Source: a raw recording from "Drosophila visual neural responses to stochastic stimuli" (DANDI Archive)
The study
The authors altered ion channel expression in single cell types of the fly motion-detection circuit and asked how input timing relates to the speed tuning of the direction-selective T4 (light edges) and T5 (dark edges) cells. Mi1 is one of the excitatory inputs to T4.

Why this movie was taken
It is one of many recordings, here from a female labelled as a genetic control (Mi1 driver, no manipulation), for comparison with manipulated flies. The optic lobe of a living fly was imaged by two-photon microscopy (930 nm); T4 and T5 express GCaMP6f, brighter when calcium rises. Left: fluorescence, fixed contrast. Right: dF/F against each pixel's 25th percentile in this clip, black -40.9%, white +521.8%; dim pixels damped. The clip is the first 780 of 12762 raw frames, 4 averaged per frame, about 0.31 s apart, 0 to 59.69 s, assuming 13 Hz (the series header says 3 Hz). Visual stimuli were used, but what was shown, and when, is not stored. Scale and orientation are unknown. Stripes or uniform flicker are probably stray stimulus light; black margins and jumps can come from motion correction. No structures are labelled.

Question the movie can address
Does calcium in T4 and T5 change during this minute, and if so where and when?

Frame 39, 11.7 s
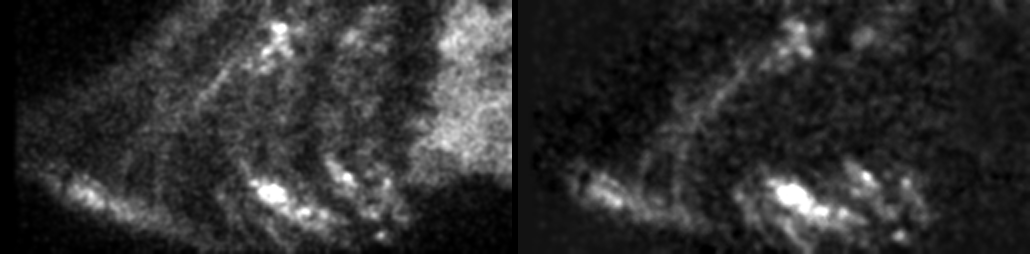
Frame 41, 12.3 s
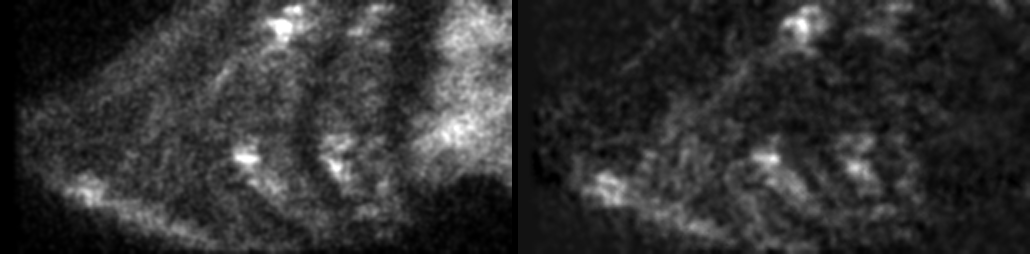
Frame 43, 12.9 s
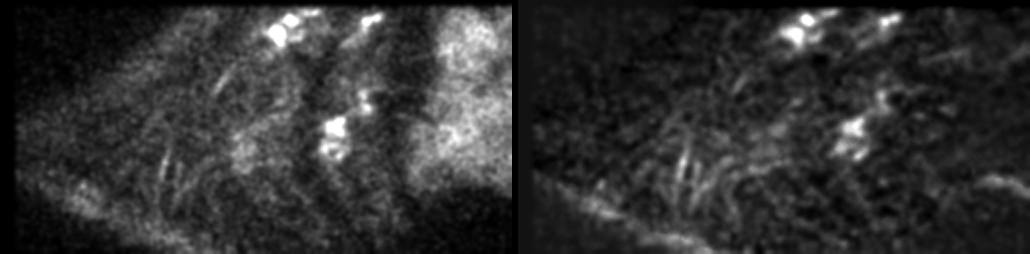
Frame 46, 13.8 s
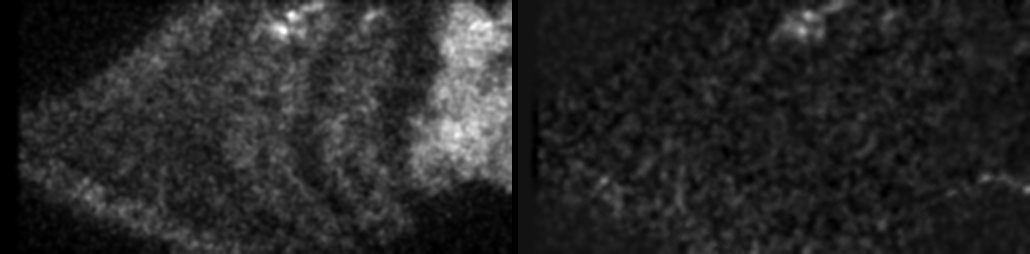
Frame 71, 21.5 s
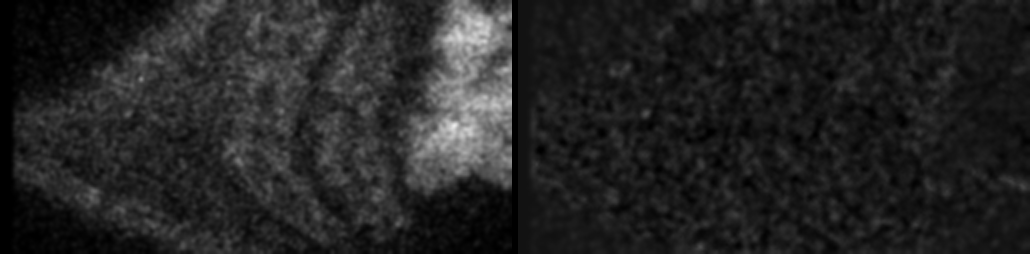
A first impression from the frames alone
A four-step, 48 s sequence that behaves like direction crossed with edge polarity. Calcium fronts cross the lower band ends near 11, 23, 35, 47 and 59 s. Travel is away from the lower ends at 11 and 23 s, toward them at 35 and 47 s, and away again at 59 s. The lower strip is active in steps 1, 3 and 5 only. Two alternating properties, one switching every step and one every second step, close after four steps. That is what a shuffled or fixed list of two directions by two edge polarities would give. The stimulus log is missing, so the circuit itself may allow the protocol to be reconstructed. The round 12 s step also mildly supports the assumed 13 Hz clock over the 3 Hz header value. The stimulus reading is inference.

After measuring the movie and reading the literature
Fly motion cells reveal the missing stimulus order
In three of three control flies examined, calcium fronts in motion-detecting cells ran one way twice and then the other way twice, and stray stimulus light in six of six flies shows the scene brightening and darkening alternately, as a standard light-and-dark edge test would do.

Limits first: the excerpt covers one full cycle and the start of a second, and no stimulus log was seen. Later repetition is therefore untested, and the stimulus is inferred.

T4 cells respond to light edges and T5 to dark edges, with four directional subtypes (abstract) that send axons to separate lobula plate layers. The first reader saw fronts near 11, 23, 35, 47 and 59 s and guessed two directions crossed with two polarities. The pixels support this.

In the main movie the lower-band front moves away from the lower ends in steps 1 and 2 and toward them in steps 3 and 4 (4 of 4, each p=0.0005). Step 5 starts at the lower end, but its slope is not significant. The lower strip responds in steps 1, 3 and 5 (dF/F 1.90, 2.20, 1.99) and not in 2 and 4 (0.03). Two points were missed: the upper strip responds, more weakly, in steps 2 and 4 (0.57, 0.24), and the dominant stripe switches with direction, though not exclusively.

The strongest evidence is not neural. Background light goes low, high, low, high, low and begins to rise again in 6 of 6 movies. Steps 1, 3 and 5 therefore brighten the scene, and 2 and 4 darken it. In the two movies with the cleanest light, half-times are about 12 s apart within a direction but 8.7 or 14.4 s apart across the reversal. Other movies scatter up to 16.4 s, where tissue signal leaks in.

Fronts reverse in the same order in 3 of 3 Mi1 controls, 12 of 12 complete steps, though two steps in one fly rest on 5 frames. A short template matches best at 48.0 s in all three. Against this, a longer template fails in one fly, and in two flies step 5 is not the closest match to step 1. The other three movies were usable for polarity and timing only. All six subjects sharing one order favours a fixed list, but a shared random seed would look the same.

Frame averaging, percentile baselines and registration cannot reverse fronts or alternate strips. Uneven stray light may affect the weak upper-strip signal. I infer T4 dendrites below, T5 dendrites above, and opponent layers in stripes 1 and 2.

This is ordinary biology. The nearest paper I opened, PMC13211874, says T4/T5 recordings always started with ON and OFF edges in four directions to choose regions. The source paper was not readable. What remains is practical: stimulus order can be recovered from these archived images. An extra early wave in the main movie is not consistent across flies and stays unexplained.

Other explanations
1. Shuffled list: about 4%. 6 of 6 subjects share one light/dark order with similar times. A shared random seed would look the same.
2. Intrinsic 12 s rhythm: under 1%. Background light outside tissue steps with the events, at similar times across flies.
3. Registration or projection artefact: under 2%. Registration shifts in the main movie have SD 1.0 and 0.6 binned px, against fronts moving about 24 binned px/s. Damaged single frames exist (frame 40). Averaging 4 raw frames (0.31 s) blurs fronts but cannot reverse them. The 25th-percentile dF/F and fixed contrast rescale brightness but cannot alternate strips; I recomputed dF/F from the fluorescence panel.
4. Stray light making the strip pattern: under 2% for the lower strip (dF/F about 2 after background subtraction). For the weaker upper strip, uneven stray light could contribute to its drift and its 49 s bump, though its main rise comes while stray light is falling.
5. A longer list with vertical edges: about 3%. Step 5 in the main movie resembles step 1 (map r=0.75, against 0.47, 0.49, 0.21), but other2 and other3 do not show this ranking, and the excerpt ends too soon to exclude later epochs.

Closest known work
Nearest: PMC13211874 (passages read). T4/T5 recordings 'always started by showing ON and OFF edges moving into four directions of motion used for the automated ROI selection', at 20 deg/s. Same: an opening probe crossing polarity with direction. Differs: four directions, against two seen here. Left as new: only the order and roughly 12 s timing in this archive, recovered from images.
PMC10522332 (passages read): T4- or T5-dominant regions identified by light versus dark edges following Agrochao et al. 2020; no order or duration in the passages returned. A guessed id for Agrochao (PMC7502748) was not open.
PMC5047565 (passages read): each cardinal direction activates its own lobula plate sublayer, with gratings rather than edges.
PMC5582866 (abstract only): T4 ON, T5 OFF, four cardinal subtypes.
PMC6823504 (passages read): no edge probe found.

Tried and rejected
Unfiltered lag correlation in other4, other5 and other6 peaks near 23 or 6 s because diffuse light dominates. High-passing them left no 48 s repeat (r -0.034, -0.007, -0.068 for the short template); calcium fronts were not shown to be detectable there, so this is no evidence of absence, but it is also no support. Step 1 half-time in the main movie varies from 9.3 to 12.2 s by crossing and method. A first half-time script returned nothing. Lower-strip front direction is inconsistent: step 1 n.s., step 3 -0.086 (p=0.0005), step 5 -0.199 (p=0.04), and too little signal in steps 2 and 4. My earlier wording that light steps generally carry an extra wave is withdrawn after a check. The 12 s step supports 13 Hz only weakly; at 3 Hz it would be 52 s, which a protocol could also use.

